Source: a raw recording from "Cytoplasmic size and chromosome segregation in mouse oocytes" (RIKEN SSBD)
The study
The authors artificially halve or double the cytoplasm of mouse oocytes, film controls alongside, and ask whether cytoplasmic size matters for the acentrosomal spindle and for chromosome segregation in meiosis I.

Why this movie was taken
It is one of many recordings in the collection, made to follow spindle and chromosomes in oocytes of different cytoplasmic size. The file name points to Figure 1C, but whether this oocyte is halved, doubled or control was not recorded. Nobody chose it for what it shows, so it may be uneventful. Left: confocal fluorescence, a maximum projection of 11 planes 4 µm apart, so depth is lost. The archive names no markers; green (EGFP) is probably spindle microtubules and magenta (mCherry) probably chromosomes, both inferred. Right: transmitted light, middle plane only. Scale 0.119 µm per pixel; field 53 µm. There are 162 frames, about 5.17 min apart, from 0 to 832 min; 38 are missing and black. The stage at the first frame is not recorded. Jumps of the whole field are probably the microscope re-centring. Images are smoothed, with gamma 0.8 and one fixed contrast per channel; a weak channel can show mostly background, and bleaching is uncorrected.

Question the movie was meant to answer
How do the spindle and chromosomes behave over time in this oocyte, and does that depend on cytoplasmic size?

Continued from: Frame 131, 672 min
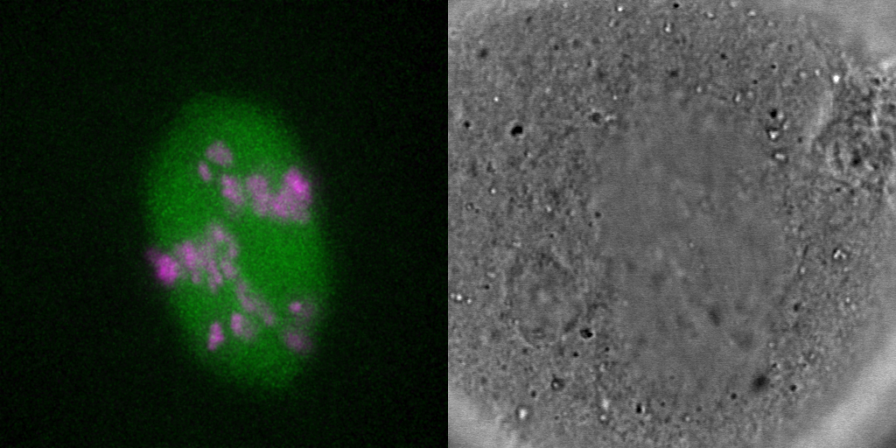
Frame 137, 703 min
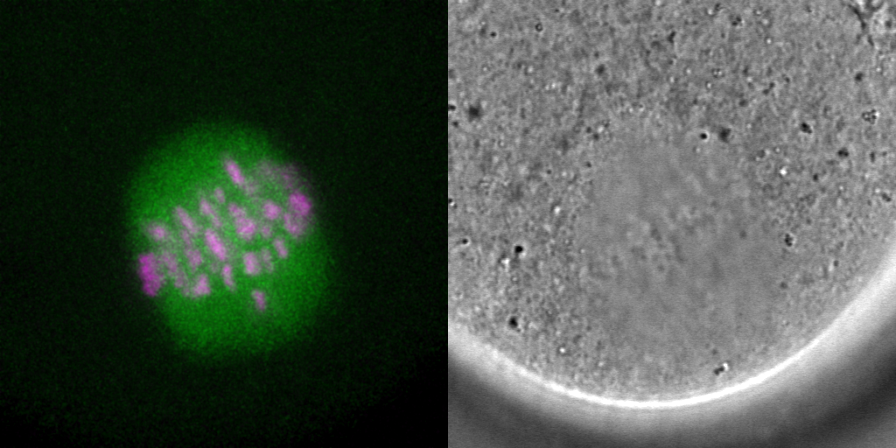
The oocyte has organised both retained chromosome sets into one shared, barrel-shaped meiosis II spindle, supporting the fusion and furrow regression inferred earlier. The change is quick: by 687 min the microtubule mass has shortened from about 36 to 29 µm and the separate groups are converging. By 692 min they form one oblique belt across the middle, which largely persists at 703 min. The spindle also widens from about 21 to 24 µm, so tilt alone does not explain the shortening; motor-driven sliding and bundling are probably compacting the merged arrays.

Many chromosomes now stretch parallel to the spindle axis, as expected if sister kinetochores are pulled toward opposite poles. Congression is incomplete: one body lies off the belt toward the cortex-facing end, and the 40 dyads expected from both sets cannot be counted.

That end lies about 5 µm from the cortex, closer than before, although refocusing may contribute. The rim in this plane curves like a circle about 65 µm across, smaller than the roughly 80 µm suggested before envelope breakdown. The section may lie off the equator, so this is a lower bound and does not show a halved oocyte.

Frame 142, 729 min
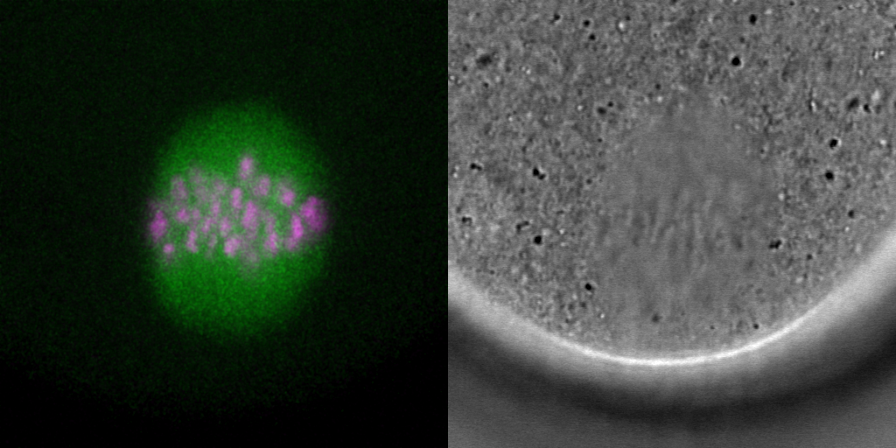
The oocyte is drawing the chromosomes of its shared spindle into a tighter metaphase II belt and turning that spindle end-on to the cortex. The body lying off the belt at 703 min is no longer separate by 713 min, so the last obvious straggler has probably congressed. One body still projects slightly on the side away from the cortex. The belt thins to roughly 10–13 µm, and many chromosomes remain stretched along the axis in both channels, consistent with bipolar tension. At least 25 bodies seem resolvable, with overlap, which fits retention of both sets.

The belt swings through nearly 30°, from clearly oblique to nearly parallel with the nearby rim, mostly by 718 min, while spindle length holds near 29 µm. The cortex-facing end is nearest the rim at 729 min, but the distance varies by 1–2 µm between frames and the rim is out of focus, so migration is not established. In other mouse oocytes, metaphase II spindles are held close and parallel to the cortex (PMC8448345).

No anaphase is visible, as expected if Emi2 is restraining APC/C.

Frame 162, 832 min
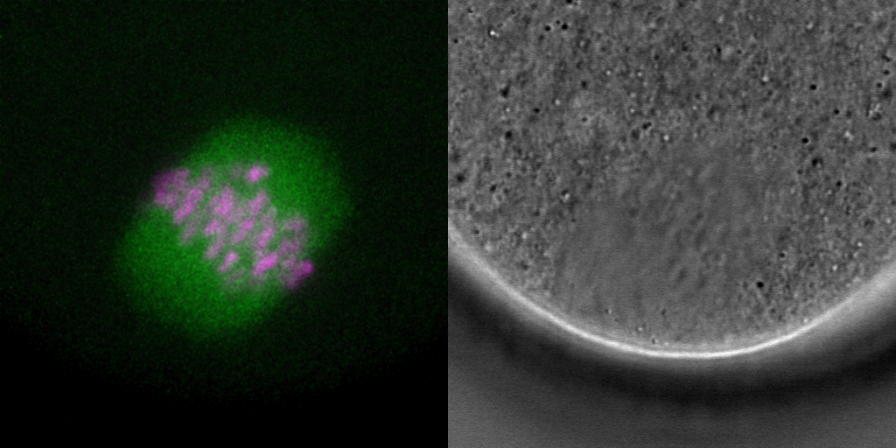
The oocyte is holding what is probably a metaphase II arrest on its single shared spindle, about 140 min after the chromosomes gathered into one belt. No chromosome groups separate and no second protrusion forms, as expected if Emi2 keeps restraining APC/C without fertilisation.

The arrest is dynamic. The belt tightens to about 8 µm at 770–776 min, deepens to 10–11 µm at 791 min, tightens again to about 7 µm by 812–816 min, the most plate-like it has been, then appears about 10 µm deep at 832 min with one body projecting on the side away from the cortex. Chromosome oscillation or spindle tilt could explain these cycles.

The spindle stays about 28–29 µm long apart from a slight dip near 791 min, but its orientation rocks. The belt turns nearly 20° from its earlier end-on position by 744–750 min, swings back to within about 10° by 765–791 min, then turns again to roughly 30° by 832 min. Cortical actin and cytoplasmic flow may be turning it. The distance to the cortex fluctuates by 1–2 µm without a clear trend until it narrows slightly at the end.

Both chromosome sets probably remain inside, although 40 dyads are not countable. With size group unrecorded, this failed polar body extrusion cannot be attributed to cytoplasmic volume.

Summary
A mouse oocyte assembles its spindle without centrioles. Chromosomes probably promote microtubule growth, motors sort the microtubules into two poles, and an actomyosin furrow should expel half the homologues. This oocyte kept its germinal vesicle through 124 min and lost it by 129 min. Microtubules were clear around the condensed chromosomes by 160 min and lengthened into a spindle by 212 min. The bivalents then circulated for hours, probably while attachments were corrected, gathered into a loose belt by 388 min and tightened into a plate-like band 8–9 µm deep by 455–465 min. Meanwhile the spindle crept toward the cortex, its centre moving from about 18 to 12 µm from the cell edge between 212 and 512 min. Homologues began to separate between 512 and 527 min, about 6.4–6.7 h after envelope breakdown, and reached about 32 µm apart by 605 min as a furrow pinched an unusually large protrusion. The microtubule bridge parted at 620 min, but the furrow regressed. Both chromosome sets formed spindles without visible nuclear re-formation, and these fused from 651 min. One shared belt formed by 692 min and persisted to 832 min, probably as metaphase II arrest.

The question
The movie answers the question partly. It shows spindle and chromosome behaviour clearly: microtubule growth around chromosomes (160–171 min), elongation (212 min), slow, reversible congression (217–465 min), anaphase I (527–558 min), failed polar body extrusion (605–672 min) and a shared spindle (692–832 min). Equal segregation remains unproven because chromosomes overlap in projection, and 38 frames are missing, including the two just before the first anaphase view.

It does not answer whether this depends on cytoplasmic size. The group is unrecorded, the whole cell is never in view, and one oocyte offers no comparison. The rim curves like a cell about 80 µm across before envelope breakdown and about 65 µm across late, when the imaged plane may be off the equator. Whole mouse oocytes measure about 70–80 µm (PMC4728387), so a halved oocyte is not indicated, but neither estimate is secure.

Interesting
1. The furrow regressed after deep ingression and bridge parting (605–672 min). In three other recordings of this set the polar body stayed separate while in view, including one about 35 µm across, so a large protrusion, here about 41 µm, does not by itself prevent sealing. Midbody sealing may have failed; photodamage or earlier manipulation could explain it. I am fairly confident of regression, but not of its cause. Membrane and myosin imaging across known size groups, with low-light controls, would test this.

2. Two spindles became one bipolar spindle within about 40 min. It was about 29 µm long, shorter than the roughly 34 µm meiosis I spindle despite probably holding twice the chromosomes. Ordinary mouse spindles average about 36 µm in meiosis I and 30 µm in meiosis II (PMC4728387), so its length looks normal for its stage, while it was a few µm wider than the meiosis I spindle. Extra chromosomes may widen a spindle rather than lengthen it. Fusion is likely; the scaling idea is tentative. Inhibiting kinesin-5 or dynein, and measuring spindles in 3D after induced cytokinesis failure, would test both.

3. The merged spindle stood nearly end-on to the cortex at 729 min, then rocked, turning nearly 20° by 750 min, partly back by 791 min, and to about 30° by 832 min. Altered cortical actin or spindle shape may disturb orientation. Confidence is moderate, since tilt is uncertain; 3D tracking with actin imaging would help.

